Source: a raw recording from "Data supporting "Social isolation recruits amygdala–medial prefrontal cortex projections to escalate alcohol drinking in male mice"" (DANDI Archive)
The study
The authors image neurons of the basolateral amygdala or medial prefrontal cortex in male mice before or during social isolation, in a cued two-bottle drinking task and a resident-intruder task. They ask how isolation and the amygdala-prefrontal pathway affect alcohol drinking and neural responses to alcohol and social contact.

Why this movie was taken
It is one trial (22 of 30) of one of many sessions, not chosen for what it shows. Mouse Cohort13b-M2-1, freely moving, before isolation, is offered 15% alcohol and water. Prelimbic cortex is filmed with a one-photon miniscope through a GRIN lens; GCaMP7f brightens when a neuron is active. Left: background-filtered fluorescence, fixed contrast. Right: each pixel minus its 25th percentile in the clip (a difference, not dF/F). The clip is 200 frames, 0 to 59.7 s, about 0.3 s apart, each averaging 3 raw frames. Cue light at 9.8 s signals about a minute of access; alcohol licks (4) from 28.4 to 29.2 s; no water licks recorded. Amygdala axon terminals are stimulated optogenetically on this trial, but light on and off times are not stored. The animal is not visible. No motion or bleaching correction was added; scale not recorded.

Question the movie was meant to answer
Does prefrontal activity change around the cue, terminal stimulation or licking, and if so when and where in the field?

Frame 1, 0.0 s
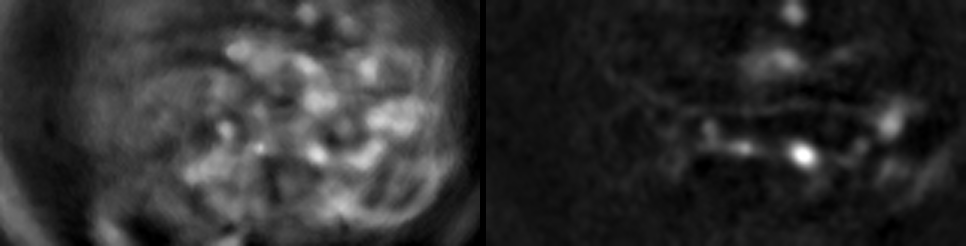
Prelimbic cortex is a local network in which excitatory pyramidal neurons, held in check by inhibitory interneurons, combine inputs about cues, internal state and likely outcomes. One of those inputs is the basolateral amygdala, whose glutamatergic axons are known from other work to excite both pyramidal cells and interneurons, so driving its terminals can raise firing in some cells and suppress it in others. When a neuron fires, calcium enters through voltage-gated channels and GCaMP7f brightens. The signal decays more slowly than the spikes, so it reports recent firing rather than single spikes. This trial will test whether the cue, terminal stimulation or alcohol licking changes which cells are active.

About 10 s before the cue, the network is sparsely active. Many cell-sized bodies crowd the filtered view, but that brightness also reflects indicator level and resting calcium. Only a few stand well above their own low level: one compact soma strongly, another near the lens margin moderately, and a few others weakly. This is probably ongoing spontaneous firing, though some cells could be decaying from activity before the clip. The faint thin lines could be dendrites or vessel edges shifted by brain motion. Most cells are near their own baseline, leaving room to detect recruitment, but less to detect inhibition.

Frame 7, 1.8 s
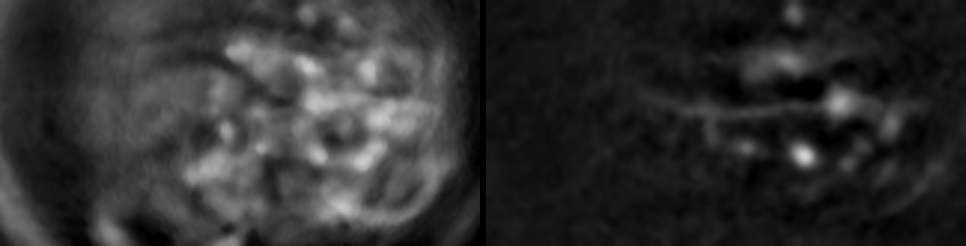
A new neuron has joined the sparse activity while the cells active at the start quiet down. Between the strongly active soma and the one near the lens margin, a cell that was at its own low level begins to brighten at about 1.2 s and is still climbing at 1.8 s. GCaMP7f responds within a fraction of a second, so a rise over several frames probably means a run of spikes raising calcium faster than pumps and buffers clear it.

Meanwhile the strongest soma and the margin cell dim gradually. That supports the earlier suggestion that some cells were decaying from activity before the clip, although a decline this slow probably includes some continued firing.

The cue is still 8 s away, so it cannot be the cause. Terminal stimulation cannot be excluded, but one cell rising alone looks more like spontaneous turnover. The dark patches beside the new cell may come from background filtering, so they are weak evidence for inhibition.

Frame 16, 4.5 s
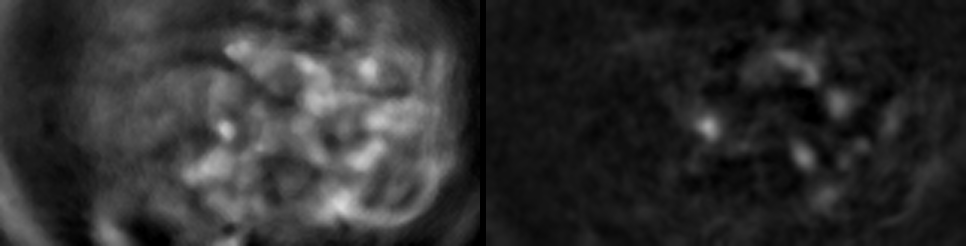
Activity is passing to different neurons again. The cell that began rising before 1.8 s peaks at 2.1 s and then fades to roughly half by 4.5 s, while the originally strongest soma keeps declining. Both fall more slowly than GCaMP7f usually does after a brief burst, so their firing probably tapers off rather than stopping outright. On the opposite side of the active cluster, a soma jumps up modestly at 2.1 s and fades over about 2 s, as after a few spikes.

Beside that soma, a second one, only weakly raised at 3.6 s, climbs frame by frame from 3.9 s and is the brightest by 4.5 s. That steady climb suggests a continuing train of spikes rather than one volley. Another spot, at the edge of a diffusely active patch, rises slightly earlier, from 3.6 s, and a third, weaker one is just emerging. Shared input could link them, but chance overlap is as likely. The cue is still 5 s off, so this is baseline turnover unless the terminals are already being stimulated.

The long thin line fades well before the soma it meets, and it was present before that cell fired, which favours a shifting vessel edge over its dendrite.

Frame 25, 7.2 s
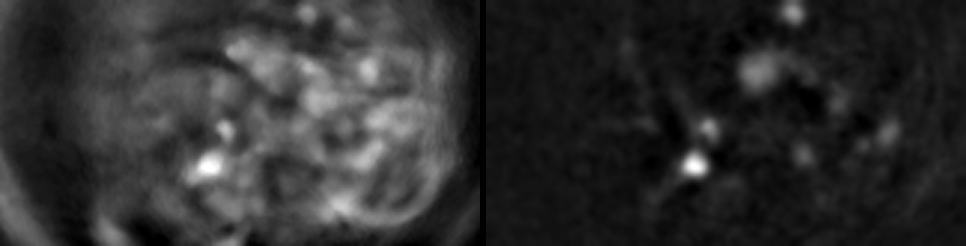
The network keeps handing activity to new neurons, now with its steepest rise so far. A soma right beside the previous leader, the one that flickered at 2.1 s, is barely above its own low level at 6.6 s, yet by 7.2 s it is the brightest in the field. Such a steep rise probably reflects a dense run of spikes loading calcium much faster than the cell can clear it. Over the same 0.6 s a broader, softer-edged body also brightens, perhaps a neuron out of the focal plane.

The previous leader peaks near 5.4 s and falls only slowly until 6.6 s, so its firing probably continued at a declining rate. Two other cells, both up by 5.4 s, stay active, one at the field's edge and one toward the lens margin.

The two late onsets could share an input, including stimulated amygdala terminals, but most cells do not join, and the cue is still 2.6 s away. Staggered spontaneous bursts remain the simpler reading. A faint streak leaving the new leader could be its dendrite, but similar streaks nearby suggest motion.

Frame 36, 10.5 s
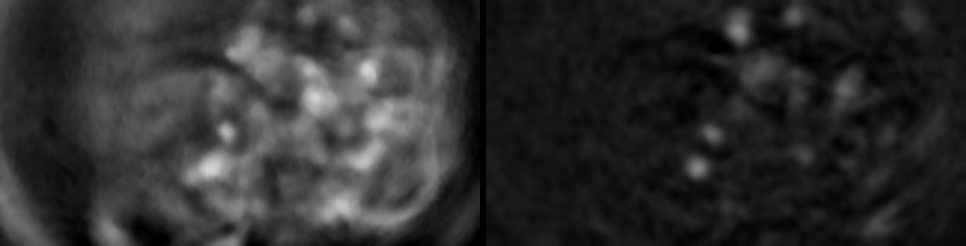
The cue comes on while most of the network is winding down, and it is not followed at once by broad recruitment. The neuron that burst at 7.2 s fades steadily over the next 3 s, slowly enough that some firing probably continues. The soft-edged body holds most of its calcium until about 8.4 s, then weakens, and the small soma beside the burst cell loses about half of its signal over the same 3 s. Between that soma and the soft-edged body, a weak spot comes up by 9.0 s and fades by 9.9 s, another brief pre-cue event.

One compact body beside the soft-edged one is absent at 9.9 s, faint at 10.2 s and clear at 10.5 s, about half a second after the cue. It may be a cue response, terminal-driven firing or another spontaneous burst; one onset cannot separate these. Paired dark patches nearby and arcs along the lens margin suggest brain motion, so persistence is needed to confirm firing. A cell toward the margin is also raised, but its patch was active by 8.4 s, so the cue did not start it.

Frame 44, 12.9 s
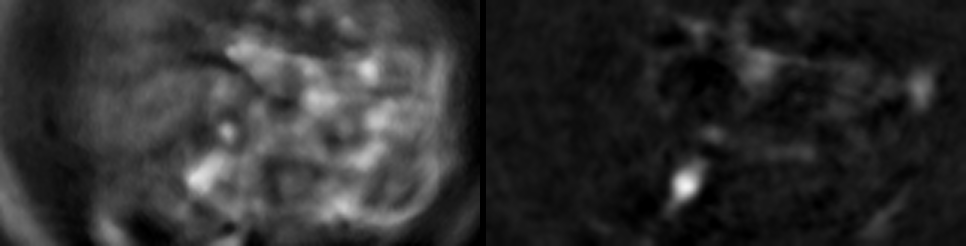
About 2.5 s after the cue, one neuron begins the strongest burst of this interval, while most of the earlier active cells keep quieting. Up to 12.0 s the cell that burst at 7.2 s is still losing calcium slowly. At 12.3 s a soma just beside it starts to rise, and it is far brighter by 12.9 s. The small soma next to them stays in place, so this is probably a second, adjacent neuron rather than the old one shifted by brain motion. Its tapered outline probably includes its neighbour's residual signal.

The compact body seen just after the cue peaks at about 10.8 s and is down to about half by 12.0 s. That persistence favours a real, brief burst, though its cause remains open. A fainter spot comes up beside it by 11.4 s, with a dark patch between them that advises caution. A cell near the lens margin also rises from 12.3 s, as the soft-edged body recovers from its dip. The near-coincidence with the new burst could reflect shared input, including terminal stimulation. However, new streaks and a dark patch around the soft-edged body suggest motion, and recruitment remains limited to a few cells.

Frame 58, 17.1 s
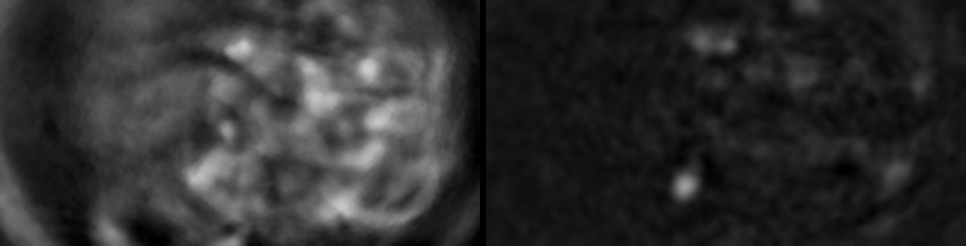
The network settles into a quieter state 3 to 7 s after the cue, with no sign of broad recruitment. The neuron that burst at 12.9 s peaks near 13.5 s, then loses roughly half its signal by 17.1 s. That is slow for GCaMP7f after a single brief burst, so its firing probably tapers. Its tail fades too, leaving a rounder soma, as expected if the tail was its neighbour's residual calcium.

Turnover continues weakly. By 14.4 s a small soma near the upper end of the cluster and a cell beside the fading soft-edged body are both active. Another at the field's upper edge joins by 15.0 s, and these last two fade gradually, which favours real transients. The margin cell also declines.

The thin streaks are mostly gone by 15.0 s, consistent with motion. The fainter spot near the small upper soma, seen on and off since 11.4 s, strengthens slightly at 16.8 s, so it is probably a weakly active cell. A patch near the lens margin appears at 17.1 s, but nearby contrast shifts, so it needs confirmation. Nothing here isolates a cue or terminal-driven response.

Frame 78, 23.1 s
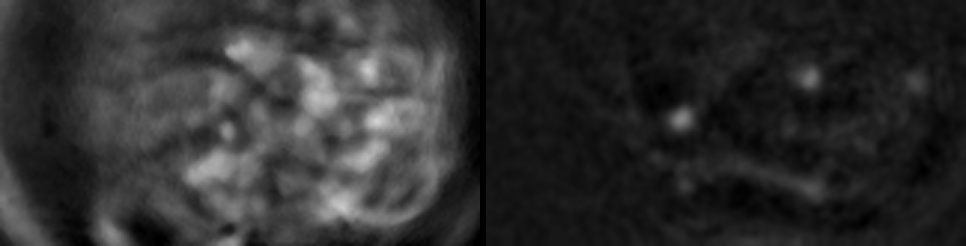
Activity passes to a new small set of neurons between cue and drinking, still without broad recruitment. The cell that burst at 12.9 s declines to a faint spot by 23.1 s. A cell near the lens margin brightens between 18.9 and 19.5 s, then slowly fades. A second, in what was a faint diffuse patch at 17.1 s, emerges over the same time, is brightest at 20.4 s and keeps more than half of that signal to 23.1 s, probably through continued firing. A third rises at 19.8 s and is nearly gone at 23.1 s, as after a short burst, and a weaker cell lower down follows at 21.3 s. Dark bands at 20.1 s suggest motion, which could sharpen the apparent timing, but these somata outlast them.

Between 22.2 and 23.1 s another soma abruptly becomes the brightest, alongside a long thin process ending near that weaker cell. This could be a dendrite filling with calcium, but the dark band beside it also fits a shifted vessel edge.

These staggered onsets fall 9 to 13 s after the cue and over 5 s before licking, favouring ongoing turnover, although terminal stimulation cannot be excluded.

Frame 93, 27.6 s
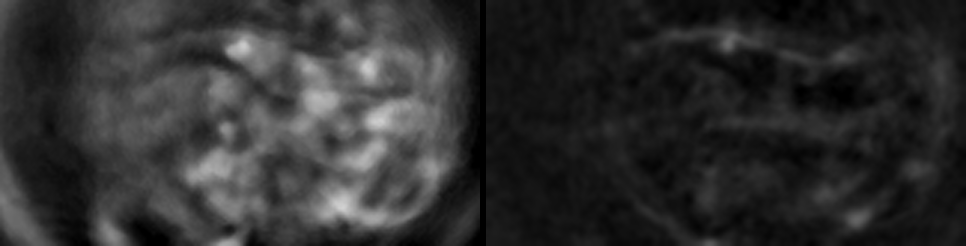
Single neurons keep taking short turns before drinking, and then whole-field motion becomes the main change. Only about one cell is clearly active at a time, against four or five before the cue, so the network has thinned. The soma that led at 23.1 s is down to about half by 24.0 s and barely visible by 24.6 s, among the quickest falls so far. Even this is slower than the roughly 0.1 s decay of GCaMP7f after a few spikes in cerebellar boutons (PMC12045362), so its firing was probably brief, but perhaps not a single volley. The thin process beside it is still there at 24.6 s and lingers faintly at 25.2 s, which weakens the dendrite reading and favours a vessel edge.

The compact soma near the upper cells fades as its neighbour starts to brighten at 24.0 s, peaks near 25.2 s and is weak by 27.0 s. A cell at the lens margin is clear by 26.1 s and persists to 27.6 s.

From 27.0 s, long streaks with paired dark patches span several cells, probably brain motion as the mouse moves, perhaps toward the spout. The dark patches are therefore poor evidence of inhibition, and the spot on the upper streak is uncertain. Licking is still 0.8 s away, with no broad recruitment before it.

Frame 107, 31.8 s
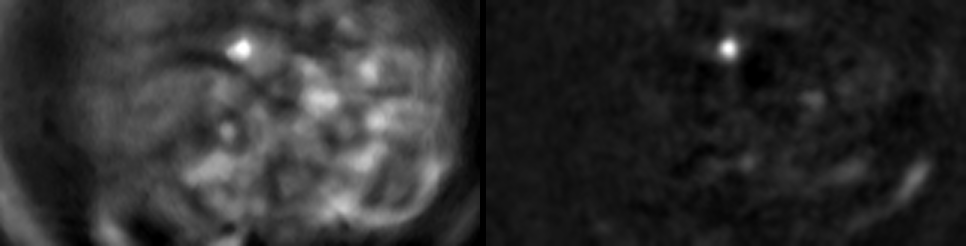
Alcohol licking passes without broad recruitment, in one of the quietest stretches of the trial so far, and the clearest burst comes later. Across the licks (28.4 to 29.2 s), one small new spot appears low in the cell cluster at 28.8 s, within the bout, and fades to about half by 30.3 s. It could be a brief lick-related transient, but the streaks around it show that brain motion continues.

A patch at the lens margin strengthens gradually to about 30.6 s, then weakens. It was already faintly raised before the first lick, so licking did not start it. Its outline, stretched along the margin, may include an edge shift. The margin cell noted at 27.6 s fades.

Where the small upper soma fired at about 14 s, a neuron becomes the brightest by far between 31.2 and 31.8 s, probably the same cell in a dense run of spikes. The weaker spot on the upper streak lay slightly to one side of it, so that earlier signal may have been mostly motion. The dark patch beside it predates this burst, so it is not evidence of inhibition by it. A weak second patch also emerges at 31.8 s. At over 2 s after the last lick, a delayed alcohol response, terminal stimulation and spontaneous turnover all remain possible.

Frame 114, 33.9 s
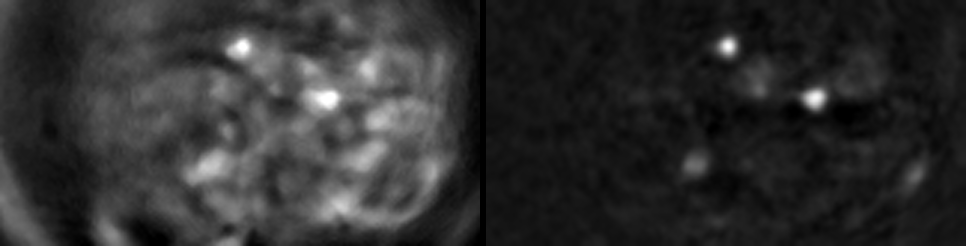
Two neurons are now strongly active together, about 3 to 5 s after the last lick, while most of the network stays quiet. The soma that burst by 31.8 s dims only slightly through 33.9 s. GCaMP7f would normally lose much more than that after a brief burst, so the cell probably keeps firing. The weak second patch becomes a compact soma, climbing stepwise to a plateau near 33.3 s. This slower build-up suggests spikes accumulating over more than a second, unlike its neighbour's abrupt onset.

A third soma, lower in the cluster, appears only at 33.9 s and needs confirmation. It lies exactly where the neuron that burst at 7.2 s was, so it may be that cell firing again. The lens-margin patch weakens further.

The dark patch beside the first soma vanishes between 33.0 and 33.3 s although that soma stays bright, so filtering around a bright cell cannot fully explain it. A faint diffuse patch then rises there. Release from inhibition is possible, but the thin line and new dark band beside the second soma favour motion. The staggered onsets suit continued turnover, without excluding a delayed alcohol or terminal-driven response.

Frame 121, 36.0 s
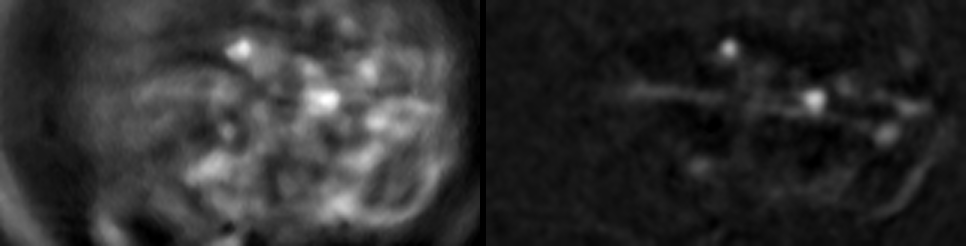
The two co-active neurons now diverge, while shorter events come and go around them. The first soma loses roughly half its signal by 36.0 s, so its firing is probably tapering. The second dims only slightly, about 3 s into its plateau, which suggests continued spiking. The third soma, uncertain at 33.9 s, stays in place at 34.2 s and then fades to a faint spot by 36.0 s, confirming a brief, modest burst.

Near the lens margin, an elongated patch appears at 34.2 s, peaks around 34.8 s and weakens. It could be a neuron with a process, but the line joining it toward the second soma and its stretched shape also fit a shifted vessel edge. Below it, a compact body, faint at 35.7 s, is clear at 36.0 s and looks more like a soma starting to fire.

Long streaks and a margin arc strengthen from 35.4 s, so brain motion has returned. Five to seven seconds after the last lick, activity remains confined to a few cells, with nothing to isolate an alcohol or terminal-driven response.

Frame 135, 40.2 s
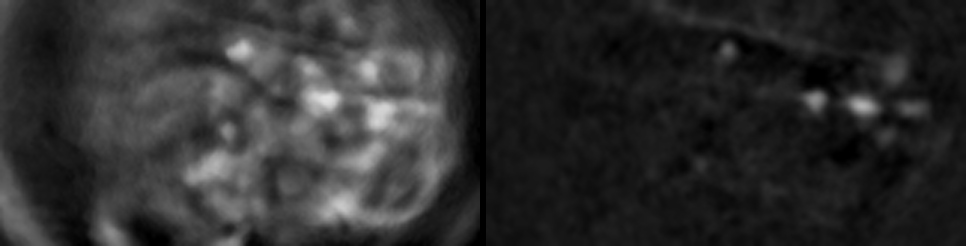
Activity shifts toward the lens margin while the two co-active neurons run down. The elongated margin patch brightens again by 36.6 s, peaks near 37.0 s and declines over about 3 s. It outlasts the streaks, which are mostly gone by 38.1 s, so it now looks more like a real neuron with renewed firing than the vessel edge considered earlier. The compact body below it does not build up as its start suggested; it fades from 36.6 s, as after a modest burst.

The first soma is faint by 40.2 s. The second loses its signal slowly, probably because its firing is tapering after the long plateau.

Between 39.6 and 40.2 s a body between the second soma and the margin neuron becomes the brightest, and a broader, weaker body beyond it starts to rise. This fits a fast burst with a second cell joining, but a new streak and dark patches show motion returning, and the first spot was already bright in the filtered view, so both need to persist. At 11 s after the last lick, activity is still staggered and sparse, with no lick-locked or clear terminal-driven response.

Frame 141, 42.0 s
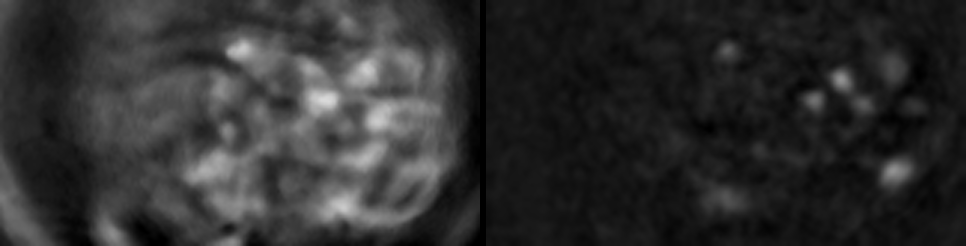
Two more neurons start firing almost together while the previous leader runs down. Between the second soma and that leader, a cell barely visible at 40.8 s becomes a compact soma by 41.1 s, peaks near 41.7 s and is already slightly dimmer at 42.0 s, as after a short burst. Over the same frames a larger body at the lower lens margin emerges and is still climbing at 42.0 s, probably through continued spiking. Both strengthen as the upper streak and its dark band fade, which favours firing over motion, although recovery from that dark band may add to the first cell's rise.

The body that needed confirmation at 40.2 s stays in place, peaks by about 40.5 s and then loses more than half its signal, consistent with a brief burst. The broader body beyond it peaks at 40.8 s and fades slowly after the streak has gone, so it is probably active too. The second soma fades only slightly.

A weak, diffuse patch also appears low in the cluster from 41.4 s, perhaps an out-of-focus cell. With four or five onsets in 1.5 s, a shared input, including stimulated terminals, is possible, but most cells do not join, and licking ended about 12 s earlier.

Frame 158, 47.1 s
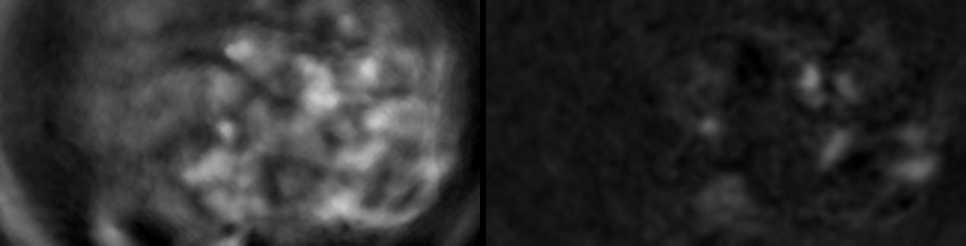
Firing passes from the upper pair of cells to a few neighbours, with several staying active for seconds. The compact soma thought to have fired only a short burst by 42.0 s in fact stays bright to 44.4 s and is down to about half by 46.2 s, so it probably kept spiking. The lower lens-margin body stops climbing by about 42.3 s. As it declines, the active outline stretches toward the margin by 43.2 s, to where a patch was active around 30 s, so a neighbouring cell there has probably joined. The previous leader is lost by 43.8 s.

The diffuse low patch strengthens to about 44 s and fades gradually, which supports real activity, from an out-of-focus cell or several overlapping ones. An elongated body between the second soma and the margin body emerges at 42.9 s, is clear by 43.8 s and persists to 47.1 s, so it is probably a neuron despite its stretched shape.

From 46.5 s a soma directly beside the second soma and two spots at the margin brighten nearly together, and a distant small spot follows by 47.1 s. Shared input is possible, but new dark patches suggest motion, so these need to persist. Recruitment remains sparse, about 18 s after licking.

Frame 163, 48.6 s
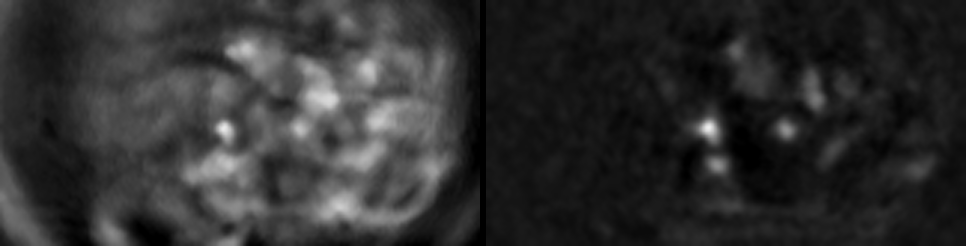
Three neurons start firing in sequence within about 1.5 s, a cluster of onsets similar to the one around 40 to 41.5 s. The distant small spot from 47.1 s is confirmed as a soma: it climbs frame by frame to a peak near 48.3 s and barely dims by 48.6 s, so spikes probably keep adding calcium for over a second. A second soma, deeper in the cluster, is absent at 47.4 s, clear at 47.7 s and peaks by about 48.0 s, suggesting a shorter burst. A third, just below the first, emerges by 48.3 s and is still rising. The first lies where the leader of about 5 s was, and the second where a cell burst briefly near 20 s, so activity is probably returning to cells that fired before.

Meanwhile the margin area weakens, as do the elongated body and the diffuse low patch, so activity moves rather than spreads. Shared input, local excitation or terminal stimulation could link the three, but their staggered starts also fit chance turnover, about 19 s after licking.

The thin line reaching the first soma fades by 48.6 s while the soma stays bright, favouring a vessel edge. The diffuse upper patch at 48.6 s fills an earlier dark area, so it may be motion.

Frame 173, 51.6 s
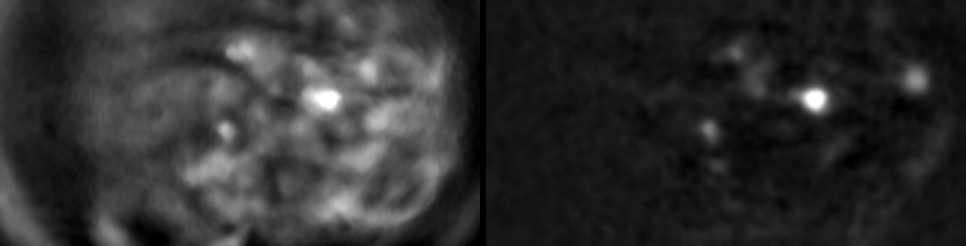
One neuron now dominates while the three that fired in sequence run down. A weakly raised, elongated spot at 48.6 s becomes a compact soma by 49.2 s and is very bright by 50.1 s, then stays so to 51.6 s. It lies where the second soma was on its plateau around 33 to 36 s. That cell had faded gradually by about 46 s, so the same neuron is probably entering a second long episode, about 17 s after its first began. GCaMP7f would normally fade visibly over 1.5 s after a brief burst, so firing probably continues, although display saturation may hide its peak and early decay.

Of the earlier trio, the first soma declines slowly, the second is almost gone, and the third dims from 49.2 s, so its rise was short.

An upper soma flashes at 49.2 s and fades over about 2 s, as after a brief burst, though the dark patches beside it suggest motion contributed. The diffuse patch next to it outlasts those dark patches, making out-of-focus activity more likely than the motion suggested earlier. At the lens margin, another cell is faint at 50.7 s and clear by 51.6 s.

Over 20 s after licking, activity remains sparse; a terminal-driven contribution cannot be isolated.

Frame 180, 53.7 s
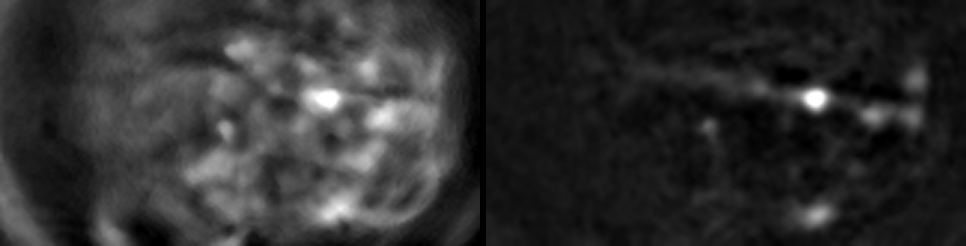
The dominant neuron probably keeps firing while one new body builds up calcium slowly near the lower lens margin. The dominant soma has stayed near its display maximum since 50.1 s, over 3 s, which a single brief burst would hardly sustain. Saturation hides its centre, but its dimmer rim has lost only about a tenth since 51.3 s. The lower body emerges by 52.8 s and is still climbing at 53.7 s, before and through the onset of motion, so sustained spiking is likely. It lies well away from the margin body active around 42 s, so it is a different cell.

Between them, a weaker spot appears at 52.2 s and fades over 1.5 s, as after a modest burst. The lens-margin cell peaks near 51.9 s and declines, as do the upper patches and the first soma of the earlier trio.

From 53.4 s, a long line crosses the dominant soma with dark bands beside it, favouring a shifted vessel edge over a dendrite. Two patches along it appear at the same moment, so their firing is unconfirmed. Recruitment remains sparse.

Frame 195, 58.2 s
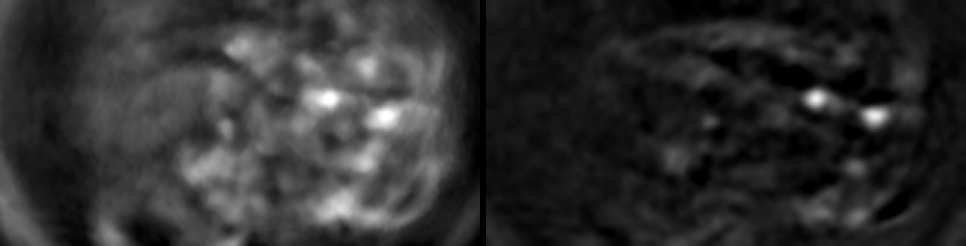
The dominant neuron finally winds down as its neighbour toward the lens margin starts a strong burst. The dominant soma stays near display maximum to about 54.6 s, then dims slowly through 58.2 s, so its firing probably tapers rather than stops.

The nearer of the two unconfirmed patches now looks like a real neuron: it peaks near 54.3 s, outlasts the fading line and declines. Between 57.6 and 58.2 s it rebounds sharply and slightly outshines the dominant soma. This fits renewed dense spiking, although streaks and dark bands return just then, so motion may add to the rise.

The lower body stops climbing at about 53.7 s and declines. By 55.8 s a soma above it and a weaker body beside it appear together; the soma peaks near 56.4 s and fades, as after a modest burst. The soma lies at the weaker spot of 52.2 s, and the body beside it where a margin cell was active near 27 s, so both are probably repeats. Shared input, including terminal stimulation, could link them, but so could chance. A spot on the opposite side of the cluster appears at 58.2 s amid the streaks and needs to persist. Nearly 30 s after licking, recruitment remains sparse.

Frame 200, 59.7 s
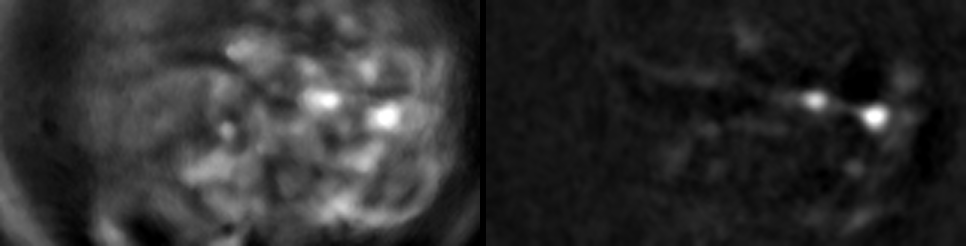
The neighbour's burst is now confirmed as real firing, while the previously dominant neuron keeps winding down. The neighbour climbs until about 58.8 s and then stays near display maximum to the end. Most streaks and dark bands fade over the same frames, so motion cannot explain its signal. Firing probably continues, although saturation could hide a modest decay. The dominant soma dims only slightly, in line with tapering spikes. The soma and the bodies near the lower lens margin also lose calcium gradually. The spot on the opposite side of the cluster peaks at 58.8 s and is nearly gone by 59.7 s, as after a small, brief burst.

One dark patch persists beside the neighbour as the others clear. Inhibition of a nearby cell is possible, but background filtering around such a bright soma or a residual shift is as likely. The weak upper patch at 59.7 s lies where a streak has just passed, so it is unconfirmed.

Across this trial, small sets of neurons took turns before the cue, after it and after licking. New onsets in the 3 s after the cue or the first lick were no more frequent than usual. Cue- or alcohol-related responses in single cells would need repeated trials to detect, and terminal-driven ones also need the light times.

